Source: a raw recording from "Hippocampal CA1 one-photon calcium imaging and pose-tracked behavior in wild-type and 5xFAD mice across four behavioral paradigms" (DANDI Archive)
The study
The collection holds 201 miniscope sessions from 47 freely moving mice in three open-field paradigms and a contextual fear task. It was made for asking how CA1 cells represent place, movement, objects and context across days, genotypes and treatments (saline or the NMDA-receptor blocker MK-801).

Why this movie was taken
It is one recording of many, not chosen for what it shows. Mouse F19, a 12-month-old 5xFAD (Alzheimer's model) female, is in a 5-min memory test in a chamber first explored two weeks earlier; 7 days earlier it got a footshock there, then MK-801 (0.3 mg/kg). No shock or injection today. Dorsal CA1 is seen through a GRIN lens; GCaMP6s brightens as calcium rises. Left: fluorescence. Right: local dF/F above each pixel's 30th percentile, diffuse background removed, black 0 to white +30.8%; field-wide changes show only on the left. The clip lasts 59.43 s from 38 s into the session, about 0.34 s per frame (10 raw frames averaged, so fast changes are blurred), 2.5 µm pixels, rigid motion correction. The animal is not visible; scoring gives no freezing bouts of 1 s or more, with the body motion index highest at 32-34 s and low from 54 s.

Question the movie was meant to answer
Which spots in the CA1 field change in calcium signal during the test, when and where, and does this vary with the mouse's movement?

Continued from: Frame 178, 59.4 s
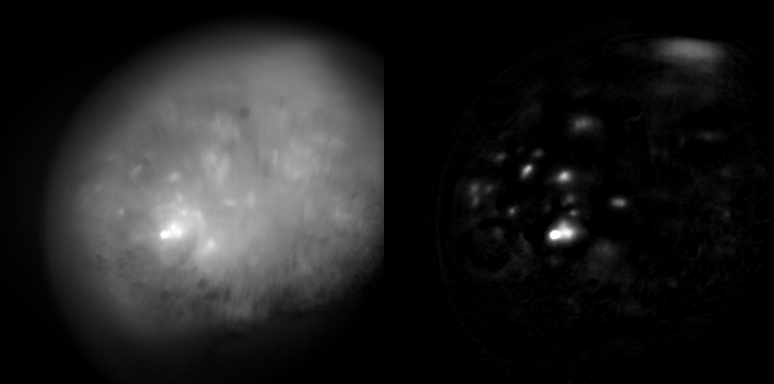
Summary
CA1 pyramidal neurons integrate CA3 and entorhinal input while local inhibition keeps firing sparse. GCaMP6s reports their recent spiking as calcium that outlasts it by a second or more. Through the minute, activity passed among small, overlapping groups, mostly in one part of the field, and several cells fired in more than one episode.

About a dozen sources were active at 0 s. Neighbouring sources surged together at 12.1–12.8 s, the strongest saturating the display. Activity then changed hands until about 19 s and fell into a lull by 21.5 s. Much of the early group fired again in a staggered surge at 22.5–24.2 s, joined by cells farther in, and a broad source built up at 27.5–29.2 s, then waned. One compact source ramped up from 32.2 s and stayed near saturation from 34.3 s until about 41.6 s. New somata fired at 45–50 s, and several cells joined at 52–58 s, including the dominant source of 12–16 s, still bright at the end. Staggered onsets and opposite changes between neighbours suggest brief shared excitation combined with cell-specific drive; neither input is visible.

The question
The movie answers this partly. It clearly shows compact sources, probably somata, changing at different times: near the early group and the bright tissue's near margin (12.8 s), in the early group, deeper pair and broad source (22.5–28.9 s), in the ramping source (32.2–34.6 s), in a new soma (46.0 s) and in the margin pair (55.7–59.4 s).

Activity does not simply scale with movement. Averaged over 2-s steps, field-wide dF/F and the number of new onsets were both unrelated to the motion index (rank correlations −0.01 and −0.04). Surges came at modest movement, only one strong new source ramped up during the 32–34 s peak, and cells fired strongly after 54 s, when movement was lowest. Some recruitment did coincide with high movement (36–38 s and 50–52 s), so individual cells could still be movement-tuned; one minute of 2-s averages, slow calcium decay and a clipped display cannot show this. Blurred patches may partly reflect focus shifts.

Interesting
1. Ensembles partly recurred. The early group of 1–2 s fired again at 22.5–23.5 s, and the 12–15 s pattern partly returned at 57–59 s, with the margin source and a compact cell at the same places; the 28.9 s group differed. Without the margin source, the second match is weaker. They might mark the same place or state. Confidence: high that sites recur, low on meaning. Test: extract cells across the session and compare coactivity with time-shuffled data and position.

2. Some sources stayed near saturation for four to nine seconds and faded slowly. Unclipped transients took about 3.4 s to halve (median), 2.7 s in the same mouse before shock and MK-801, 3.0–4.7 s in three other 5xFAD mice and 1.7 s in one wild-type mouse whose field looks different. So slow decay is not peculiar to this session. It could be sustained firing, impaired calcium clearance or 5xFAD hyperexcitability (known in CA1 slices from young 5xFAD mice, PMC8204558). Confidence: moderate for repeated spiking, low for cause. Test: deconvolved, unclipped traces in many wild-type and 5xFAD mice, matched for position and speed.

3. The roughly 90 µm coreless source ramped up over more than a second around 28 s. It could be clustered out-of-focus cells, neuropil or, since the CAG promoter is not neuron-selective, astrocytes. Confidence: high that it exceeds one in-focus soma, low on identity. Test: two-photon imaging at several depths, with histology for GCaMP-expressing cell types.

